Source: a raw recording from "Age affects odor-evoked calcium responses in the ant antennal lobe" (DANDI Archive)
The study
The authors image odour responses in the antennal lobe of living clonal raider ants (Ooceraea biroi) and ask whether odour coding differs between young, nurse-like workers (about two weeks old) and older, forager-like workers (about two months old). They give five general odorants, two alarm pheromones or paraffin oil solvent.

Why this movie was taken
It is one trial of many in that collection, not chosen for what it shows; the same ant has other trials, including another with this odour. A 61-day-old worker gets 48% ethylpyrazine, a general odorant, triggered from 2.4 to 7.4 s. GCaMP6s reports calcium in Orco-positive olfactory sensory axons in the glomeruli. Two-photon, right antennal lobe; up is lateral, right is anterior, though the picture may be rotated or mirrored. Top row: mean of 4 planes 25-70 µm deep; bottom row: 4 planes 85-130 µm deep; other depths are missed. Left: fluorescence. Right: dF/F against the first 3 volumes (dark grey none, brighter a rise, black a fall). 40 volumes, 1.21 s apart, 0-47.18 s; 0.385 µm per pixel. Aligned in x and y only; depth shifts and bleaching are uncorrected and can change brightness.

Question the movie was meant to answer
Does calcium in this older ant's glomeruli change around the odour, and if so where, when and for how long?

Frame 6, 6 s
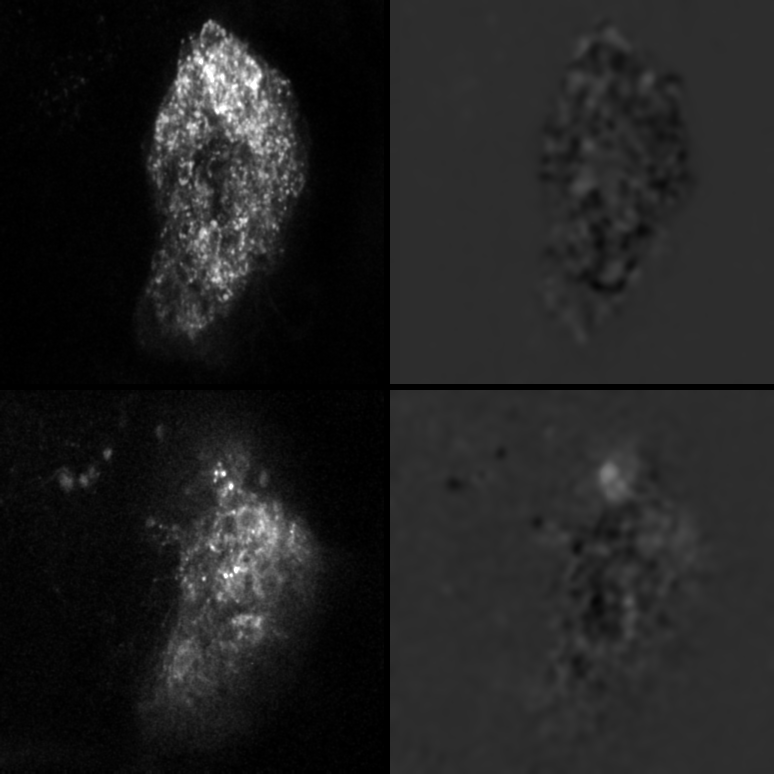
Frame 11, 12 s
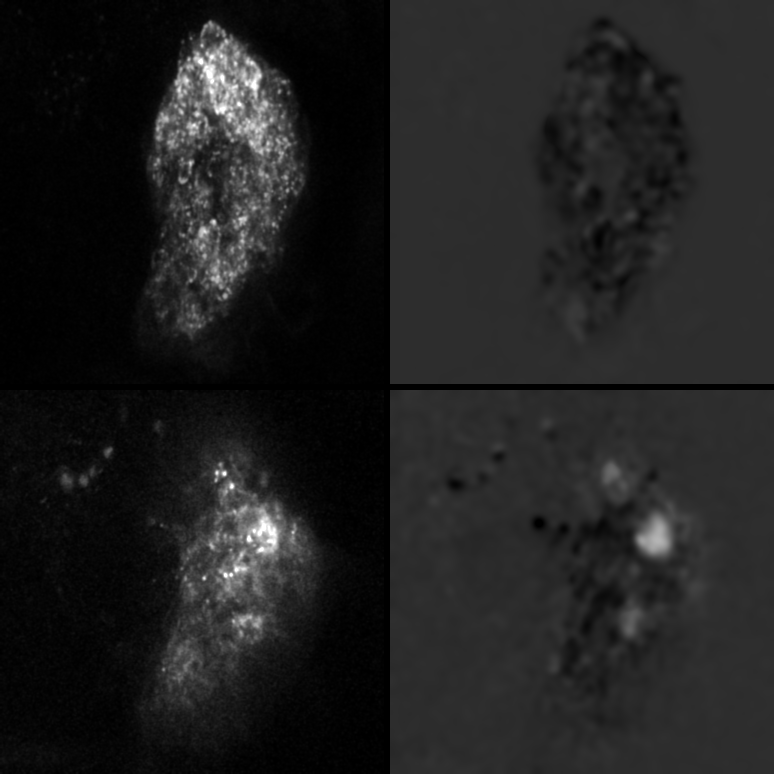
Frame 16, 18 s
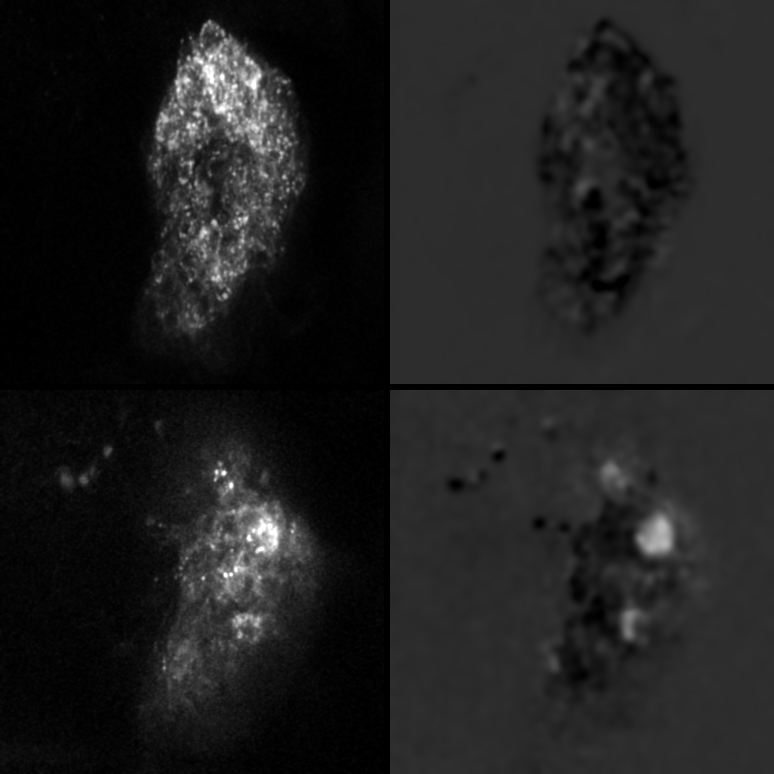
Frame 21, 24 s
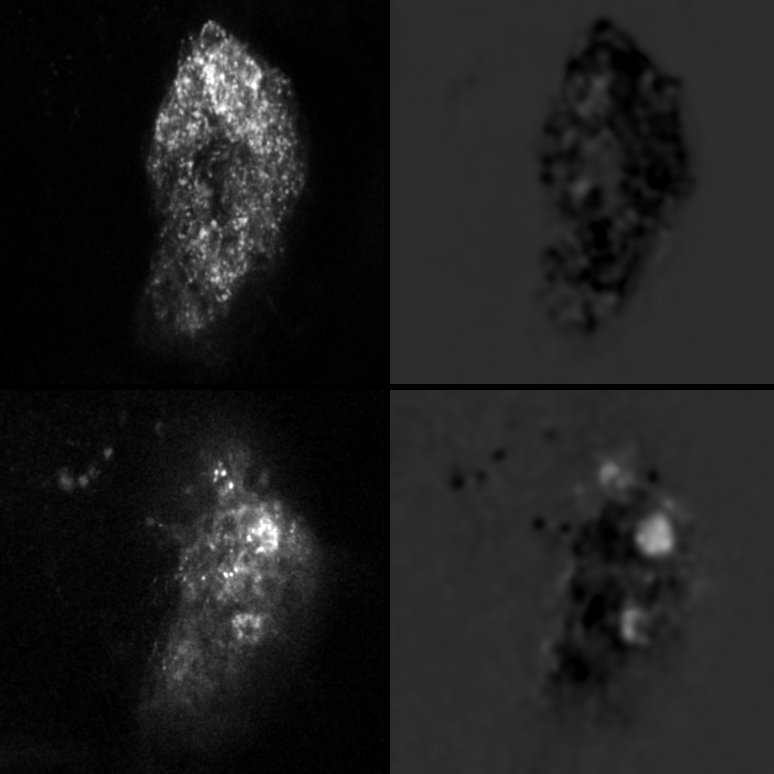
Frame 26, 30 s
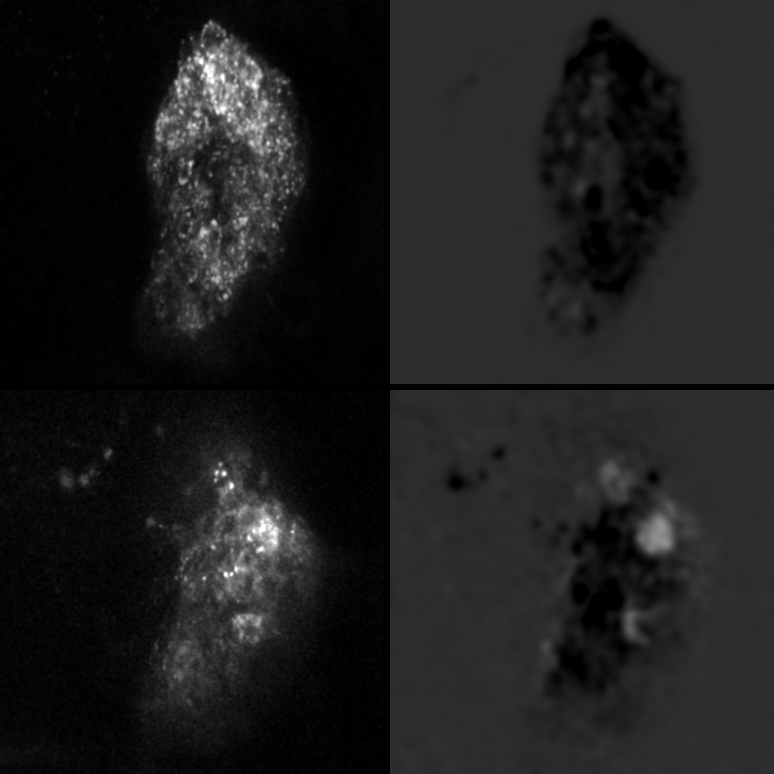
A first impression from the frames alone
Orco-positive terminals stay calcium-loaded for nearly 40 s after the valve closes. Seen: the GCaMP rise starts at 6-7 s, levels off near 13 s at almost 70%, is about 60% at 24 s and about 25% at 47 s, while the neuropil around it dims. Known: GCaMP6s decays within seconds, so indicator decay alone is too short. From the earlier notes: this ant's isopropanol trial largely falls back by about 20 s, and its repeat ethylpyrazine trial is equally lasting. Inference: lingering vapour, slow receptor shut-off or slow calcium clearance keeps the terminals loaded. The little early decline also suggests weak adaptation or weak presynaptic inhibition in this input.

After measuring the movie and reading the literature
One smell input stays on after the odour
In three of the four ethylpyrazine recordings opened, from two of three older clonal raider ants, one spot in the smell centre lights up to a five-second puff and is still lit nearly 40 seconds after the valve closes, but nothing here can tell lingering odour from a receptor that is slow to switch off.

What this recording cannot say comes first: no vapour, spike or reference-dye measurement exists here, so the cause of the effect is untested. The effect itself is plain. In this 61-day-old clonal raider ant one deep anterior-lateral glomerulus, 13 µm across, does not stop when the odour valve does. Its signal starts at 6-7 s, peaks at 0.67 near 17 s and is still 0.23 above baseline at 47 s, while the rest of the lobe loses 19%. Dividing by that loss leaves 0.53, but this correction also leaves an apparent signal in a solvent trial, so the true decay is between tau 27 s and 77 s or less certain still.

One rule applied to the uncorrected signal of every movie finds exactly one deep lasting region in each of the three readable ethylpyrazine trials, and none with isopropanol or solvent. That is 3 of 4 ethylpyrazine trials and 2 of 3 ants; the fourth moves too much. The same-ant repeat is clean. The second ant is weaker evidence: its image pattern shifts near 4.8 s, another spot appears late, and some patches change as much as the glomerulus does late on. Its glomerulus was nonetheless flat during that shift and rose at the odour.

The first reader's isopropanol comparison was with an adjoining spot, which decays with tau 7-14 s. It still shows that indicator and preparation can fall much faster. Averaging four planes could mix depths and dilute amplitude, but would not alone give one odour-dependent region at a similar place.

Continued rise until 17-20 s suggests sustained drive, although delivery delay means the odour may really end near 10 s. Residual ethylpyrazine on tubing, parafilm or antenna would do this; so would a receptor that releases slowly. Flies have such receptors: Or42b fires for minutes after some odorants, and 2,5-dimethylpyrazine is cited as long-lasting at Or33b. I give sustained drive about 80%, evenly split. Weak adaptation or weak presynaptic inhibition is not supported, since the stimulus at the antenna is unknown and an indicator ceiling could flatten the top.

The source paper counts ethylpyrazine-responsive glomeruli, reports none among its six focal ones, and notes slow decline only for 3-hexanone in PGb. I found no printed description of this glomerulus. The nearest opened paper is PMC4735300; left as new are the ant, this odorant and the axon-terminal readout. Age is untested: every ethylpyrazine trial opened is from an older ant.

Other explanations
1. Slow calcium clearance in these terminals, about 12%. For: nothing specific. Against: the continuing rise. Untestable, since no brief odour drives this glomerulus strongly.
2. Depth drift or bleaching, <5% for the main movie and its repeat: opposite sign to the lobe, odour-locked, one region under a common rule. In rec_16043239 drift is real and could inflate the late level; the spot was flat (-0.05) during the first shift and rose afterwards.
3. GCaMP6s decay alone, <3%: isopropanol falls faster.
4. Indicator ceiling, contributing about 20%: would flatten the top and slow apparent decay. Baseline ROI/rest is 2.51 in main against 1.66 in the repeat, with similar peaks 4.24 and 3.97. The excess is only at the 82nd-89th percentile of tissue; trial order unknown.
5. Weak adaptation or weak presynaptic inhibition (the reader's extra claim): not supported, as the stimulus time course is unknown.
Averaging: each deep panel averages 4 planes 15 µm apart, baseline is 3 volumes, and the clip ends at 47 s. Averaging dilutes amplitude, merges depths and can turn depth shift into change, but would not by itself give one odour-dependent region at a similar place. True duration is censored by the clip's end.

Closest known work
Nearest opened: PMC4735300 (in part): fly Or42b neurons fire for minutes after 0.5 s of methyl 2-propenoate, odorant- and receptor-specific; it likens this to pyrazine ligands in Montague et al. 2011. Same: odorant-specific response far outlasting the pulse. Differs: fly, spikes, other odorant. Left as new: an ant, ethylpyrazine, and calcium in the axon terminals.
PMC4987412 (in part): cites that 2,5-dimethylpyrazine gives a long-lasting Or33b response while pentyl acetate at Or47a is brief. Same chemical family; fly.
PMC3116233 (Montague et al. 2011; tried, unavailable): probably the true nearest, known here only from citations.
PMC5960692 (in part): fly sensory-axon calcium has a 27% 'prolonged' class with photoionisation-checked pulses; most glomeruli returned to baseline within 20 s.
PMC4994068 (in part): strong odour sustains peripheral firing, sharpened at terminals by GABA receptors; here terminals stay loaded.
PMC11265976 (in part): slow 3-hexanone decline in PGb; different odour and glomerulus.

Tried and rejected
Clipping, xy drift and generic patch change: do not explain the main movie. Other regions of the same trial as an internal vapour sensor: a few weak superficial spots fade by about 25-30 s while the main one and deep neighbours persist, but all are near noise and the correction inflates late values, so not decisive. Baseline carry-over: suggestive, not an outlier. Depth-matching rec_16046176: failed. Same-glomerulus isopropanol test: response too small to compare kinetics. Common raw rule: supports the finding, but also calls broad false regions in the motion-ruined movie and two shallow ones in rec_16043239, so it is not proof against drift. Earlier ant imaging paper and Montague et al.: not available.

